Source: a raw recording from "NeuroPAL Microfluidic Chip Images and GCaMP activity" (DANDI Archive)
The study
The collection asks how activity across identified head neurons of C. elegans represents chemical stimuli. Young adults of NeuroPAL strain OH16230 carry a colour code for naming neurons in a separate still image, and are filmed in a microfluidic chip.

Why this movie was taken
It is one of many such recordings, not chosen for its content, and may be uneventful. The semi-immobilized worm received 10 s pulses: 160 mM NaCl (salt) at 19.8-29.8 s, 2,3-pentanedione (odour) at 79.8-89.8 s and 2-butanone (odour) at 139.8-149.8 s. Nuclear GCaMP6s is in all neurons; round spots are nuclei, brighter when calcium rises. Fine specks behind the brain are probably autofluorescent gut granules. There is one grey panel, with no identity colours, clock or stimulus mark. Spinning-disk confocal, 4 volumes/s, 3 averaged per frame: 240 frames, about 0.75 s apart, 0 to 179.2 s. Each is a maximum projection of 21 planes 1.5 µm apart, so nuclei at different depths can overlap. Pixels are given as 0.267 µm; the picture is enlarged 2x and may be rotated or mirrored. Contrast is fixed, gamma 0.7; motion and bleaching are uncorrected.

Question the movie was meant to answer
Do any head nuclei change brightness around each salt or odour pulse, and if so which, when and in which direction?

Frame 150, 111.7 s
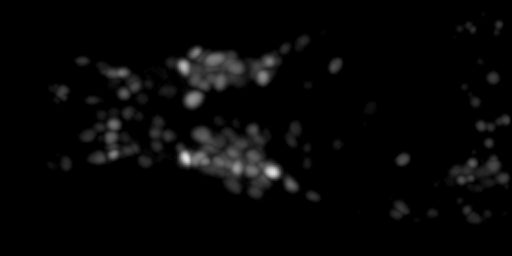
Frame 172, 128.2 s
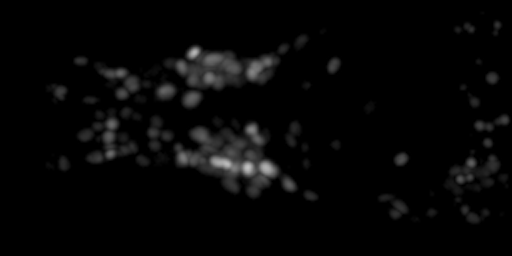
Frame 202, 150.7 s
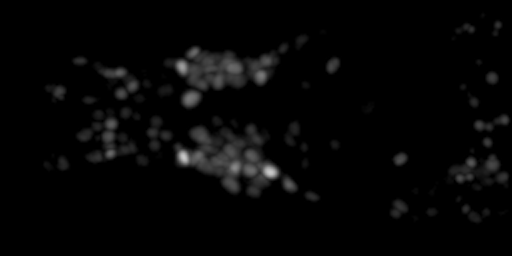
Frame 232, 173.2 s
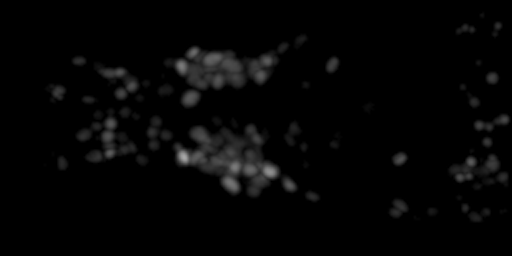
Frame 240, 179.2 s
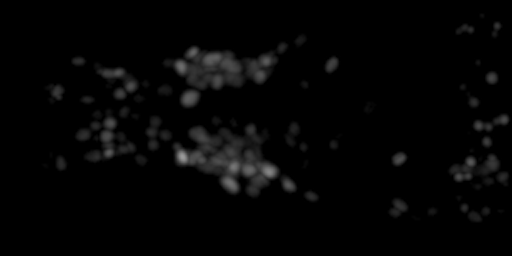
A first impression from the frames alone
A nose-end pair responds to butanone throughout the pulse and is silent to salt and pentanedione. Seen: the two nose-most nuclei are nearly invisible in most frames, are clearly bright at 143.2 s, weaker but raised at 148.5 s, and faded by 150.7-153.0 s. Nothing comparable appears at 25.5 or 81.7-83.2 s. Established knowledge: amphid odour neurons have their cell bodies behind the nerve ring, so cells this far forward are unlikely to be AWA, AWC or ASH. Inference: anterior-ganglion neurons (for example inner or outer labial types) or pharyngeal neurons may sense this odour or receive fast odour-driven input. The symmetry and stimulus specificity argue against flow or motion alone.

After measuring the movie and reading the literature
Nose-end nuclei brighten for butanone in one worm
In one worm of six, two nuclei nearest the nose, one on each side, brightened sharply during a single butanone pulse and not during salt or another odour; four other worms that could be checked showed no such rise.

What speaks against a general finding comes first. The event is one response, to one pulse, in one worm. In four other worms with the nose in view, the largest nose-region rise at butanone was 0.3-2.1 units, against 12.8 here. A rise as large as this one would have stood out in all four, though one of half the size would have been missed in other2. Butanone did raise 3-10 nuclei elsewhere in each of these worms, so it was delivered. A fifth worm was not testable. Tests the claim needs and that could not be run: naming the pair from the NeuroPAL still, a buffer-to-buffer switch, repeated butanone trials, and synaptic mutants.

In the main movie, the observation holds. Two nuclei on opposite sides at the nose end stay below about 2.3 units for 140 s, through salt and pentanedione, then rise together to 16.3 and 15.4 at 142.5 s, fall to about 7 by pulse end and are gone within 2 s. That is the pair's only large rise in the movie.

Could processing have made it? Maximum projection can add or hide cells at other depths, but the spots stay in place, neighbours are steady and both sides share one time course. Averaging three volumes smooths the onset and prevents ordering it against other cells. Background subtraction and 8-bit display set the resting level near zero, so fold change is unreliable. The excerpt leaves out about 40 s before and 20 s after, where the pair might also have fired. None of these could create a rise on both sides only within this pulse.

Is it the odour? Selectivity rests on one trial each, with butanone last. Other4 gives a caution: two of its nose nuclei fall in every pulse and rebound, whatever the chemical, so nose cells can follow switching itself. The main pair's silence at two switches argues against that here, but a property of the butanone line, such as dose or gas, remains. The pair does not follow three bright ganglion nuclei with large spontaneous swings (r about 0), although another nucleus gives r = 0.54 on the pair's 1-2 unit baseline variation.

Position makes AWA, AWC and ASH unlikely, from established anatomy. BAG or labial classes are candidates by inference only. A review assigns butanone to AWC-ON. Neither source paper could be opened, and the atlas may plot this pair. The next step is to name the two nuclei and pull their traces from every worm in the dandiset.

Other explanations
1. Switch, flow or pressure at this valve: about 15%. For: in other4, two nose nuclei fall in all three pulses and rebound after each, whatever the chemical ((125,63): 8.5 to 6.1 to 10.2 pentanedione; 9.0 to 6.1 to 12.7 butanone; 7.1 to 5.0 to 8.3 salt), so nose cells in this set-up can follow the pulse itself. Against: the main pair is silent at two of three switches. No buffer-only control. 2. Something else in the butanone line (dose, dissolved gas) acting on a gas sensor such as BAG: about 20%, untested. 3. Coincident motor or state activity: about 7%. 4. Movement or focus: about 4%; contradicted by checks. 5. Indirect input from amphid odour cells rather than direct sensing: undecided. Half-rise is 1.60-1.64 s for the pair against 1.44-1.49 s for nuclei answering both odours and 1.69-1.84 s for a butanone-only ganglion pair, all within one 0.75 s frame.

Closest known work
Nearest opened: PMC8045692 (by word search), a review that assigns 2-butanone to AWC-ON. Same odour; it differs in naming amphid cells, and the passages returned do not mention a nose-end pair. Left as new: only the single-worm event in two unnamed anterior nuclei. Also opened by word search: PMC11356251 (BAG and URX as gas sensors, no butanone match), PMC7081613 (head-neuron position atlas, passages did not name this pair), PMC8367385, PMC11142724 and PMC8544517, no match. Not opened: PMC4577979 (abstract; secondary odour neurons for benzaldehyde, different cells and odour).

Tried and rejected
Movement or focus. Bright-neighbour overlap (isolated spots in the difference map). Naming the pair from position. Direct versus indirect by onset time. An after-pulse undershoot (values near zero, clipping and bleaching). From my first version: 'ten-fold', 'all-or-none' and 'AWA-like' withdrawn as unsupported; the other4 pulse-following nuclei and the correlations were missing and are now given.

